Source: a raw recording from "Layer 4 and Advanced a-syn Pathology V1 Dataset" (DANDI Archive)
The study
Alpha-synuclein preformed fibrils, which seed Lewy-like aggregates, were injected into mouse primary visual cortex (V1). Neuronal calcium was then imaged in vivo, in layer 4 (Scnn1a-Cre:GCaMP8s mice, 3-6 months after injection) and at an advanced stage (Thy1-jRGECO1a mice, 11-13 months).

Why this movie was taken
It is one of many runs collected to follow activity after injection, and was not chosen for what it shows. It is a spontaneous run in a live Scnn1a-Cre:GCaMP8s mouse, 3 months after injection; the file does not say whether the mouse received fibrils or was a control. Two-photon imaging of GCaMP8s, mainly in layer 4 excitatory neurons; it brightens when they fire and does not label aggregates. Left: fluorescence, fixed contrast. Right: same field, dF/F above each pixel's 30th percentile in this clip, 0% (black) to +162% (white); decreases are not shown, speckle is noise and embossed edges are tissue motion. The clip is 59.6 s from a longer run (raw frames 162-761 of 3000, 10 per s), four averaged per frame (about 0.4 s), so fast events are blurred. Frames were rigidly aligned and smoothed; bleaching was not corrected. Scale not recorded; the picture may be rotated or mirrored.

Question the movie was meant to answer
Which cells, if any, change in fluorescence during the spontaneous run, when, and are changes isolated or shared between cells?

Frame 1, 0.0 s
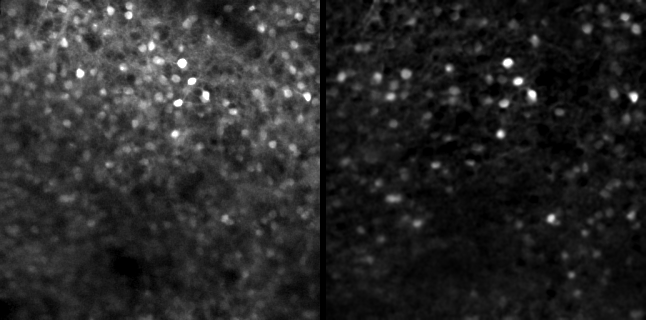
The system is the excitatory network of layer 4 in the primary visual cortex of a live mouse. These neurons receive thalamic input from the eyes, excite one another locally and pass activity mainly to layer 2/3, while inhibitory cells that are not targeted by this label restrain them. When a neuron fires, calcium enters through voltage-gated channels, binds GCaMP8s and brightens the soma; pumps and buffers then clear it. Even without a stimulus, V1 normally fires in sparse single-cell bursts and in shared events that follow arousal and movement. In other work, fibril-seeded alpha-synuclein pathology alters cortical spines (PMC5412764) and circuit function (PMC8643497), but this animal's treatment is unknown and aggregates are unlabelled, so the run can only show its activity pattern.

At the start, a minority of neurons is already well above its own baseline. A loose group of about five neighbours is strongly raised, with a few distant cells and many weakly raised ones, while the neuropil between them is only modestly raised, by about 13% in the densely labelled half. That favours firing in selected cells over a field-wide surge. Several somata bright in raw fluorescence show little dF/F, probably because of high indicator expression or steady calcium. One frame cannot tell whether the active neurons began firing together.

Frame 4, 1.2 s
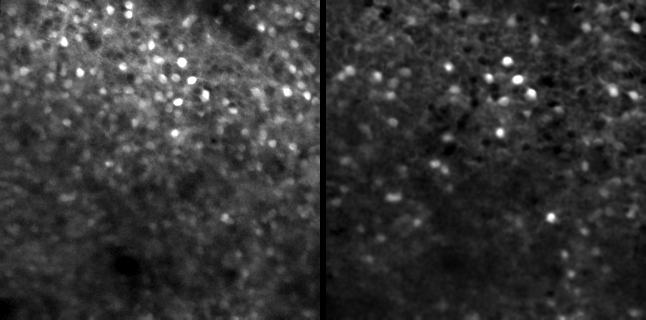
Different layer 4 neurons are switching on and off on their own schedules, while the central group stays active and the neuropil around every cell gains calcium. Four of the group's five members remain strongly raised for the full 1.2 s. GCaMP8s normally falls within a fraction of a second to about a second after a short burst, so these cells are probably still spiking, although the display ceiling could hide a partial decline.

A sixth neighbour beside the group climbs from weak to strong between 0.4 and 1.2 s, consistent with new firing. Across the field, one neuron brightens over the same period while the cell next to it fades as calcium is cleared. Such opposite changes in adjacent cells argue against one signal driving all of them.

Beneath these separate schedules, neuropil fluorescence climbs steadily by about 16% in both the dense and the sparse halves of the field. A gradual rise shared this widely fits common input to labelled dendrites and axons. Some tissue shift between 0.8 and 1.2 s could add to the last step, but the climb was already under way.

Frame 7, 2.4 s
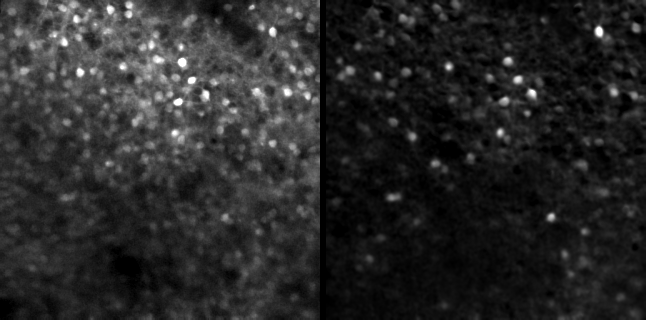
Layer 4 neuropil reaches a field-wide peak and falls back, while activity passes between individual neurons and the central group's calcium gradually declines. By 1.6 s the neuropil is about 20–25% brighter than at the start, in the dense and sparse zones alike, with little change in cell outlines from 1.2 s. Common input to labelled dendrites and axons is the likeliest source, for instance during a change in arousal. It then drops by about a sixth by 2.4 s; the tissue shifts during the last part of this fall, so focus may contribute there.

The clearest newcomer is a neuron beside the dark, probably vascular, gap: it rises at 1.6 s, becomes strong by 2.0 s and stays so at 2.4 s. Its raw fluorescence rises too, and its neighbours do not follow, so it has probably fired a strong burst on its own.

The sixth neighbour recruited beside the central group falls quickly between 1.2 and 2.0 s, as expected when spiking stops and calcium is cleared. Others dim more slowly and remain well above baseline, probably because firing continues at a lower rate. These unequal declines suggest that the group is not shutting off as a unit.

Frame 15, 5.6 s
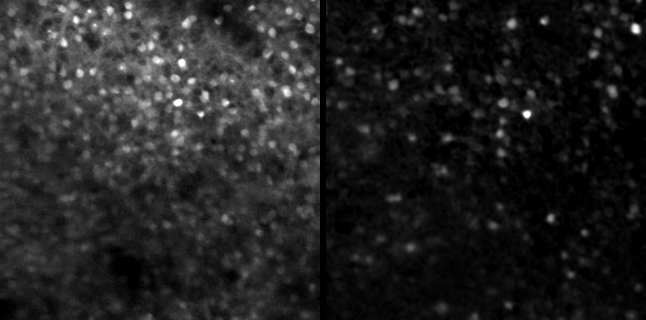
A new set of layer 4 neurons takes over as the central group quiets, and part of this change is shared. Between 2.8 and 3.6 s, a neuron at the edge of the group goes from weak to near the strongest level displayed, while cells beside the vessel-like gap and toward the field edge also rise. The neuropil rises with them, by about 7% in the dense zone and more than 20% in the sparse zone, without an appreciable change in cell outlines. More cells step up at 3.6 s than chance alignment of their separate schedules would predict, so a common input probably helped recruit them, although most neurons do not join.

Their later courses differ. The neuron at the group's edge stays bright for at least 2 s, probably through repeated spiking, while another recruit fades from about 4.0 s. The earlier burst neuron by the gap declines after 2.8 s, and two central neurons lose most of their signal while a third remains moderately raised. At 5.2–5.6 s two more scattered cells rise. Cells therefore keep their own firing durations even when onsets coincide.

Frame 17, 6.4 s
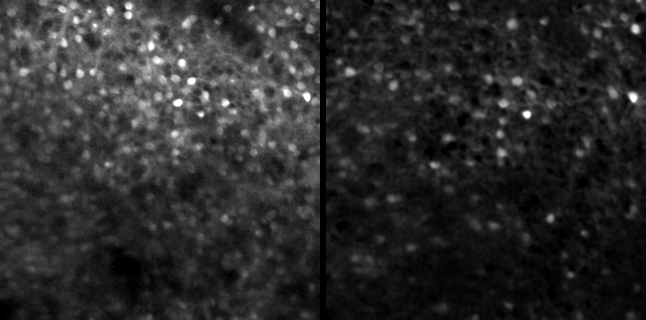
A broader, shared rise now joins the single-cell firing in layer 4. From 6.0 s, and more clearly at 6.4 s, the neuropil gains about 12% in the densely labelled half of the field and less than half that in the sparse zone, leaving many somata as dark holes. The mesh probably reports calcium in GCaMP-filled dendrites and axons during common input, such as an arousal or movement-related drive, that brings only some cells to fire strongly. Cell outlines are distorted at 6.0 s, so motion may add to it. The rise is smaller than the one that peaked at 1.6 s and is weighted toward the other zone from the one at 3.6 s, so shared drive does not always reach the same territory.

The strongest recruit, a neuron at the field edge, climbs from near baseline at 5.6 s to near the display ceiling at 6.4 s and brightens in raw fluorescence too, consistent with a vigorous burst. A neuron near the central group rises more moderately, as do a few scattered cells. Meanwhile one central neuron stays at the ceiling, and one near the vessel-like gap fades, so the shared rise does not synchronize everyone.

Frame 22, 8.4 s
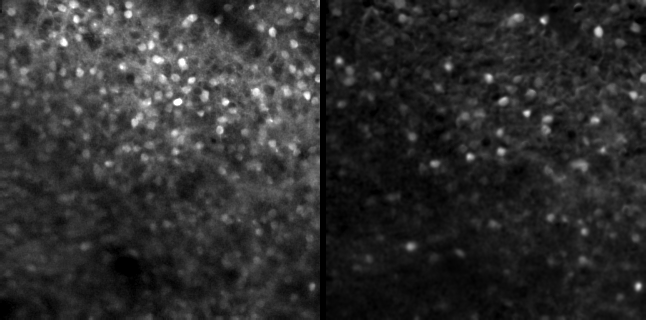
Layer 4 shifts from the shared rise back to staggered firing by individual cells. The central group is briefly re-engaged: at 6.8 s several of its members brighten together with the neuropil around them, consistent with a short pulse of common or mutual excitation. They then diverge. One fades by about 8.0 s while another stays raised, and the long-active central neuron dims slowly from the ceiling, probably as its firing rate drops. The edge neuron recruited at 6.4 s holds through 7.2 s, then declines as calcium is cleared.

New recruits come one after another. A neuron beside the vessel-like gap jumps at 7.2 s, in raw fluorescence too, and stays strong, while one beside the central group rises at 6.8–7.2 s and others farther away climb between 7.2 and 8.4 s. This spread argues against a single trigger.

The neuropil dips at 7.6 s and recovers by 8.4 s, when it is about a third above its low level on one flank of the sparse zone but less than half that on the other. Cell outlines change little over these steps, so this regional patch, including an irregular spot from 8.0 s, is probably local dendrites, axons and out-of-focus cells becoming active, despite some embossing.

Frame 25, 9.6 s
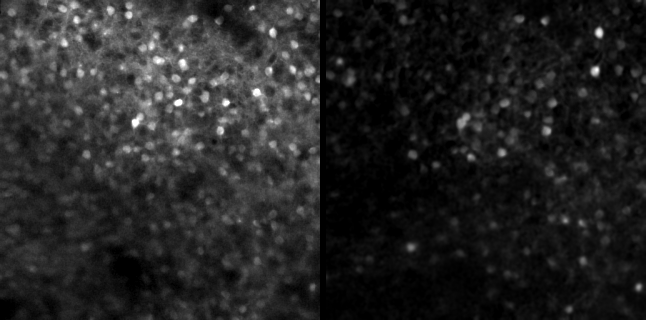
Layer 4 returns to sparse firing as the neuropil signal falls, and individual neurons stand out more clearly. A neuron toward the field edge, near the vessel-like gap, emerges by 9.2 s and is strongly raised at 9.6 s. Two touching neurons on the far side of the active zone also climb from weak at 8.4 s to strong at 9.6 s, brightening in raw fluorescence too. Shared local excitation could link these two, but signal spill between touching cells is possible. A smaller cell farther down peaks at 8.8 s and then fades, while several recruits hold steady, probably through continued spiking.

At 8.8 s the mesh with dark somata reappears, yet the strong neuron beside the gap and a stacked pair dim and then recover. Calcium could dip and rebound, but such joint reversal better fits a brief focal shift, because cell outlines change sharply at that moment. The neuropil gains little in that step, so the shift alters how somata look more than it changes the background. The irregular patch from 8.0 s fades gradually.

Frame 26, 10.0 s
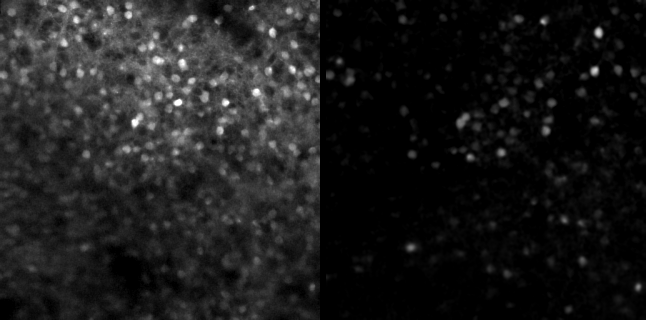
Layer 4 neuropil quietens across the whole field while its active neurons largely keep their calcium. Between 9.6 and 10.0 s the neuropil falls by about 11% to roughly its baseline level, so the near-sparse state at 9.6 s still carried a diffuse signal. Cell outlines barely change, and bright inactive somata dim less than the neuropil around them, which argues against either a focal shift or a change in illumination. Fading common input to dendrites and axons is therefore the likeliest cause, although spiking itself is not seen to stop.

The somata change less. The two strong neurons near the vessel-like gap and an isolated cell in the sparse lower region stay bright, probably through continued spiking. The touching pair dims from strong to moderate, as do several cells beside the central group; calcium clearance after slower firing fits, though part of the loss may be the removed neuropil signal. No neuron starts a clear new burst, so cell-specific activity outlasts the shared background.

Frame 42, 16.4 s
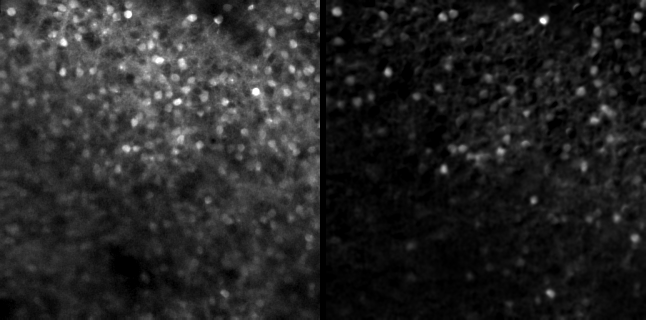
Layer 4 swaps one set of active neurons for another in staggered order, after its neuropil reaches a low at 10.4 s and rebounds by about a tenth at 10.8 s with cell outlines unchanged. That brief shared rise brings few strong bursts with it. Of the two strong neurons near the vessel-like gap, one dims over several seconds while the other peaks again at 12.8 s before fading, and the touching pair and isolated lower cell fade by about 14 s, so their firing is probably slowing or stopping.

The recruits differ in timing and duration. A neuron in the central region climbs to near the ceiling at 11.2–12.4 s and wanes from 13.2 s; a diffuse rise beside it could be local dendrites and axons, or an out-of-focus cell. A distant cell is intense at 12.0 s but much weaker by 13.2 s, like a short burst. A neuron at the gap's margin stays strong through 16.4 s, probably by repeated spiking, and thin strands near it at 12.0–14.4 s may be its dendrites. Two more, well separated, become strong between 14.4 and 15.6 s.

The textured rise at 16.4 s has embossed edges and altered outlines, so motion probably contributes to it.

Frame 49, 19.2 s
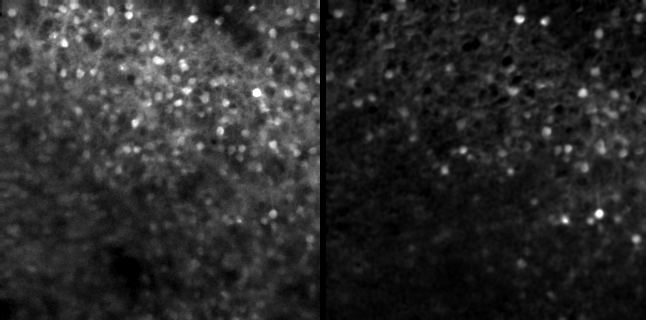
Layer 4 recruits a small local cluster, and the neuropil rises around it. In the sparser zone below the main band of active cells, a neuron rises from weak to moderate by 17.6 s and approaches the display ceiling by 18.4 s, brightening in raw fluorescence too. A close neighbour becomes strong over the same interval, and both stay high at 19.2 s. Shared input or mutual excitation could link them, but one joint onset is not proof. A faint strand extending from the brighter cell at 18.8–19.2 s is probably a calcium-filled dendrite.

Above them, another neuron bursts at 16.8–17.2 s and wanes from 18.8 s, while a nearby cell climbs more slowly and holds. The neuron at the gap's margin remains raised and its neighbour strengthens, suggesting sustained firing.

The neuropil falls by 17.2 s, then climbs from 18.0 s to about a fifth higher at 19.2 s. The first step comes with cell outlines unchanged, and the rise is about twice as large on the cluster's side of the field as opposite it. Common input that also recruits the cluster is therefore likely, with some tissue movement later in the rise.

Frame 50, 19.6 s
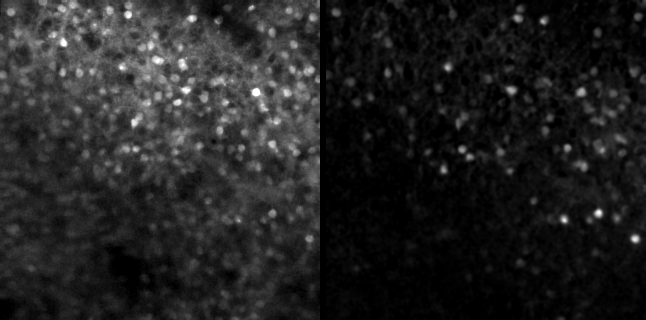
Layer 4 loses part of its diffuse background within 0.4 s while a subset of neurons keeps firing. The neuropil falls by about a tenth, and the mesh fades together with its darkest soma-shaped holes. Several cell outlines change at the same moment, so a shift in focus may explain some of this drop; fading shared input remains equally possible, because the preceding rise began while outlines were steady.

Some changes run against this fall and are better candidates for real spiking. A neuron in the upper middle of the active band goes from moderate to strong, though its rise coincides with the shift in outlines, and a cell at the field edge below the recent cluster climbs from an already raised level to strong. They lie far apart, so nothing suggests they drive each other.

The cluster's two main neurons stay high, the fainter one dipping, consistent with continued firing. One neuron near the vessel-like gap and another in the central band dim more than their neighbours; calcium clearance is plausible, but the focal change could contribute.

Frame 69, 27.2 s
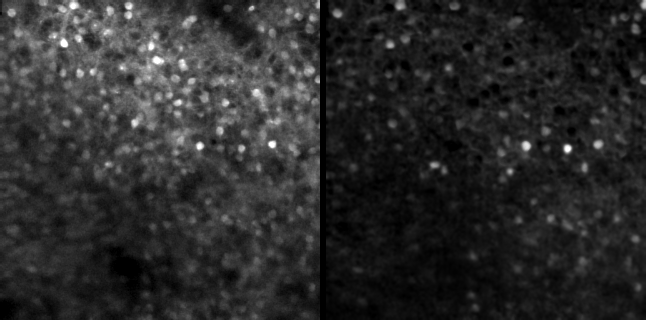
Layer 4 lets the lower cluster go quiet and recruits neurons along the lower edge of its active band. One of the cluster's two main neurons loses most of its signal by 20.8 s, as expected when spiking stops and calcium is cleared. The other and the field-edge cell decline over several seconds, probably through reduced firing.

Three spaced neurons then dominate. One is raised from 20.8 s onward and strengthens, while the other two climb over the same few seconds, one from 23.6 s and the other from 24.4 s, to near the display ceiling at 26.0–26.4 s, brightening in raw fluorescence too. Shared input could recruit this pair, but the third's earlier onset argues against one trigger for all three. A cell just below peaks at 22.8 s and wanes slowly, and the upper-middle neuron, strong through 26.4 s, fades by 27.2 s.

The neuropil builds slowly from 23.6 s, most strongly on one side of the sparse zone just below this row, where it reaches about 30% above its low level. Cell outlines are unusually steady until 26.8 s, so sustained shared input to local dendrites and axons is a better explanation than drift for most of this rise.

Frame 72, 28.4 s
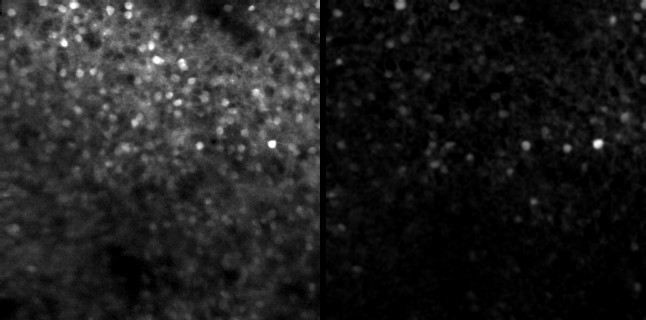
Layer 4's three dominant neurons part ways: one fires harder while the other two wind down. The neuron at the field-edge end of the row dips slightly until 28.0 s, then jumps within 0.4 s to near the display ceiling at 28.4 s, brightening in raw fluorescence too. It does so as the neuropil falls, so a renewed burst of its own spiking is the likeliest cause. The middle neuron drops from near the ceiling to less than half in 1.2 s, and the third declines a little more slowly; slower firing with calcium clearance fits both. This divergence suggests that the three are not held active by one common drive, although shared input could still have helped recruit them.

Below the row, several weakly raised neurons fade nearly to baseline by 28.4 s, but one small cell keeps its signal, probably by continued firing. The neuropil falls from 27.6 s, by about a tenth in the dense zone and a fifth in the sparse zone. Embossed edges at 28.0 s show modest tissue movement, but the fall had already begun, so waning shared input probably explains much of it.

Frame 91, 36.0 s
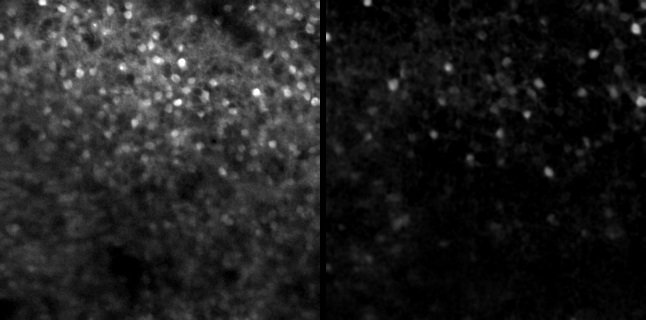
Layer 4 ends its row of dominant neurons and passes activity to scattered cells that start one after another. The row's strongest neuron rebounds briefly at 30.0 s, then falls to about a quarter of its peak by 31.6 s and is near baseline by 34.8 s. That is slower than GCaMP8s clearance alone, so its firing probably tapered off rather than stopping abruptly.

By 30.8 s a neuron at the field margin and one in the upper-middle band are strong. A neuron near the vessel-like gap bursts briefly at 33.2 s. A cell near the band's lower edge, weak at 32.8 s, reaches the display ceiling at 33.6 s, with a thin strand beside it that is probably a dendrite. Its close neighbours stay weak, which favours its own burst over local recruitment. It is already waning when another neuron farther along that edge peaks at about 35 s.

The neuropil rises at 33.2–33.6 s mainly on the side of the field that contains the lower-edge burst, by up to a fifth, and hardly at all opposite. That side is also the higher one at 31.2–32.0 and 36.0 s. Because outlines change little as the patch appears, regional activity in dendrites and axons is more likely than uneven motion.

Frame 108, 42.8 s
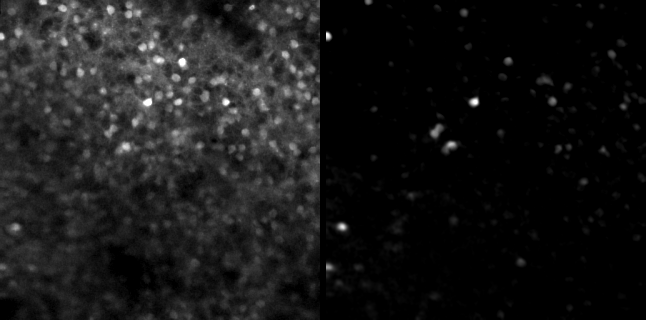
Layer 4 produces a brief local burst, then hands strong activity to a different set of neurons. Between 39.2 and 40.4 s, three neighbours in the lower part of the band rise together, one from near baseline to the display ceiling with thin strands around it, probably calcium-filled dendrites. The neuropil rises over the whole field at 39.2 s and fades elsewhere by 40.0 s, but a patch around these three stays raised until 40.4 s and disappears as they decline. Shared local input or mutual excitation fits this coincidence, although the tissue moves at 40.0 s. By 41.6 s two of the three have lost most of their signal, while the brightest wanes more slowly, as expected when firing ends and calcium is cleared.

An upper-middle neuron, strong by 38.0 s, is still moderately raised after this burst. A central neuron then climbs from weak at 40.0 s to the ceiling at 42.4 s, with cells just below it and a distant one in the sparse lower region. At 42.8 s the neuropil drops by about 15% with outlines unchanged, so a shared background fades while these neurons keep most of their calcium.

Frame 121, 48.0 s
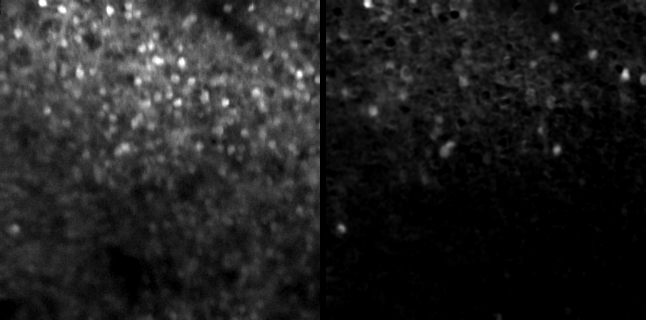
Layer 4 passes through a short field-wide lull, then retires the central neuron and recruits several widely separated cells at staggered times. The neuropil sinks to a low at 43.2 s, rebounds by about a fifth at 43.6 s with outlines steady, and builds gradually in the dense zone to 46.8 s, as a fluctuating shared input would produce. Only a few neurons stay strong through the lull.

The central neuron declines from 42.8 s over about 4 s, slower than GCaMP8s clearance alone, so its firing probably tapered off. Of the clustered cells just below it, the lower touching pair stays raised, but its stronger signal shifts from one cell to the other by 46.4 s, suggesting that each fires on its own schedule. A neuron at the band's lower edge peaks at 45.6 s, one across the band at 46.4 s and one near the vessel-like gap at 47.2 s. The last has lost half its signal by 48.0 s, like a short burst, while a field-margin cell strong from 46.4 s persists. These differing onsets argue against a single trigger.

At 48.0 s the neuropil lifts further around dark somata in the dense zone only, but the raw image is smeared, so tissue motion contributes and some somatic dimming may not reflect calcium.

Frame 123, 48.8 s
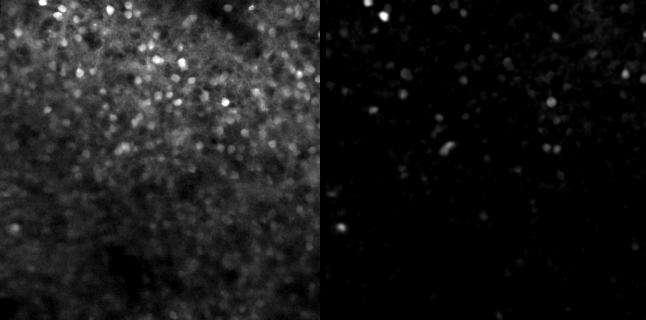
Layer 4 returns to sparse activity in selected neurons as its neuropil signal falls and the tissue settles. The haze evens out at 48.4 s, weakening in the active band and appearing faintly in the lower field, then drops by about an eighth by 48.8 s while the raw image sharpens. The uneven step at 48.4 s probably reflects motion, but the later drop reaches every part of the field, so fading shared input and refocusing are both plausible causes.

The neurons that keep their signal through this change are the best candidates for continued spiking: the touching pair at the band's lower edge and an isolated cell at the field margin. A neuron at the upper field edge climbs from weak to near the display ceiling by 48.8 s, more than doubling its dF/F as the surrounding neuropil falls, so a burst is likely even though focus recovers at the same time. One in the band becomes moderately strong. Farther along the lower edge, one neuron brightens as its neighbour dims until the two match, consistent with separate firing schedules, though a small shift could exaggerate the exchange.

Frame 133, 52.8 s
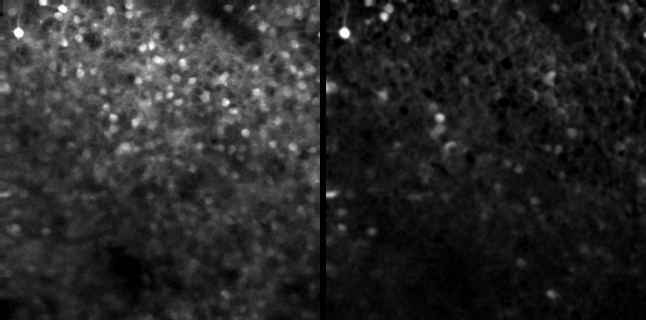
Layer 4 first falls to very sparse activity, then recruits scattered neurons, before a shared neuropil rise coincides with new bursts. By 49.6 s the neuropil has dropped by about another fifth with cell outlines steady, so a field-wide fall in shared input is likely. The upper-edge neuron nonetheless stays raised and returns to the display ceiling by 50.0 s, holding to 52.0 s. That makes sustained spiking a better explanation for its rise at 48.8 s than restored focus.

From 50.8 s many separated neurons rise weakly, so mild common input is possible. One near the vessel-like gap is near the ceiling by 51.6 s, and one at the field margin above the isolated cell becomes strong; that cell fades while its neighbours gain signal.

At 52.4 s a neuron near the upper field margin jumps from baseline to strong, and at 52.8 s it is at the ceiling with a thin process, probably a dendrite. Its soma was already visible in raw fluorescence at the same place and nearly doubles in 0.4 s, so it is bursting rather than entering the plane. The neuropil gains about a fifth from 52.0 to 52.8 s. The tissue also shifts, so shared drive and focus both remain possible, and the gap neuron's fading is hard to assign.

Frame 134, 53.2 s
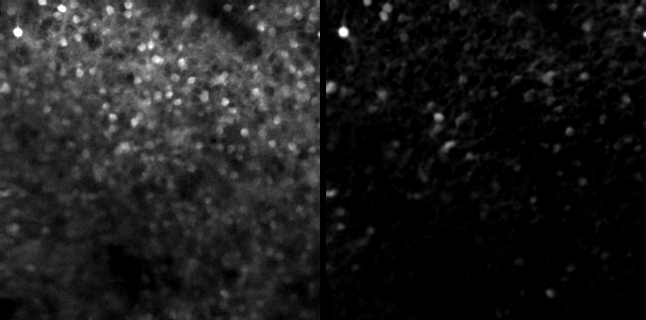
Layer 4 loses its diffuse background within 0.4 s while a few neurons hold their calcium. The neuropil falls by about an eighth, to near its baseline across most of the field, as the dark somata lose their contrast. Cell outlines change clearly in the same interval, so a focal shift and fading shared input cannot be separated here.

The intense neuron near the upper field margin stays at the display ceiling in dF/F and remains very bright in raw fluorescence through this change. Its signal therefore does not depend on the background or the focal plane, as expected of a vigorous burst with continued spiking, although its process is fainter and the tissue has not fully settled. A central neuron also stays raised while dimming, and a cell at the field margin beyond the vessel-like gap brightens; both could reflect separate firing.

Crescent-shaped somata and one small cell that flips from dark to moderately raised are more likely shifted cells than new bursts.

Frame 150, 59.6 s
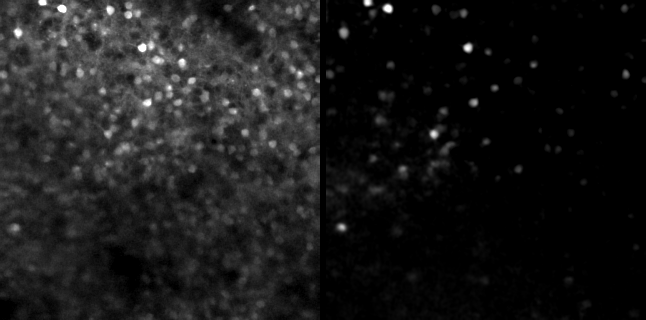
Layer 4 ends the clip with sparse, sustained firing in scattered neurons, several of which start within about a second. One neuron at the upper field edge jumps at 55.2 s and holds at the display ceiling from 56.4 s; its neighbour rises with it at 55.2 s, sinks by 56.0 s and rises again at 56.4 s. At 56.4–56.8 s two band neurons, one at the field margin and an isolated lower cell also step up, and a central cell gains further, as the neuropil recovers by about 15%. Common input could recruit this subset, though such a coincidence is not rare in this clip. One band neuron peaks at 58.0 s and the other at 59.2 s, so prolonged spiking follows individual courses.

At 58.0 s the neuropil lifts by about a tenth for a single frame and falls again with cell outlines unchanged, a brief shared fluctuation without a matching wave of strong bursts.

Two neurons beyond the centre peak at 55.2 s and decline by 56.4 s, like short bursts, though the tissue moves then. The intense upper-margin neuron declines, rebounds at about 56.8 s, then fades. The largest crescent brightens again and contains two touching cells with different time courses, so it is probably active rather than merely shifted. Field-wide neuropil swings thus coexist with mostly staggered firing.

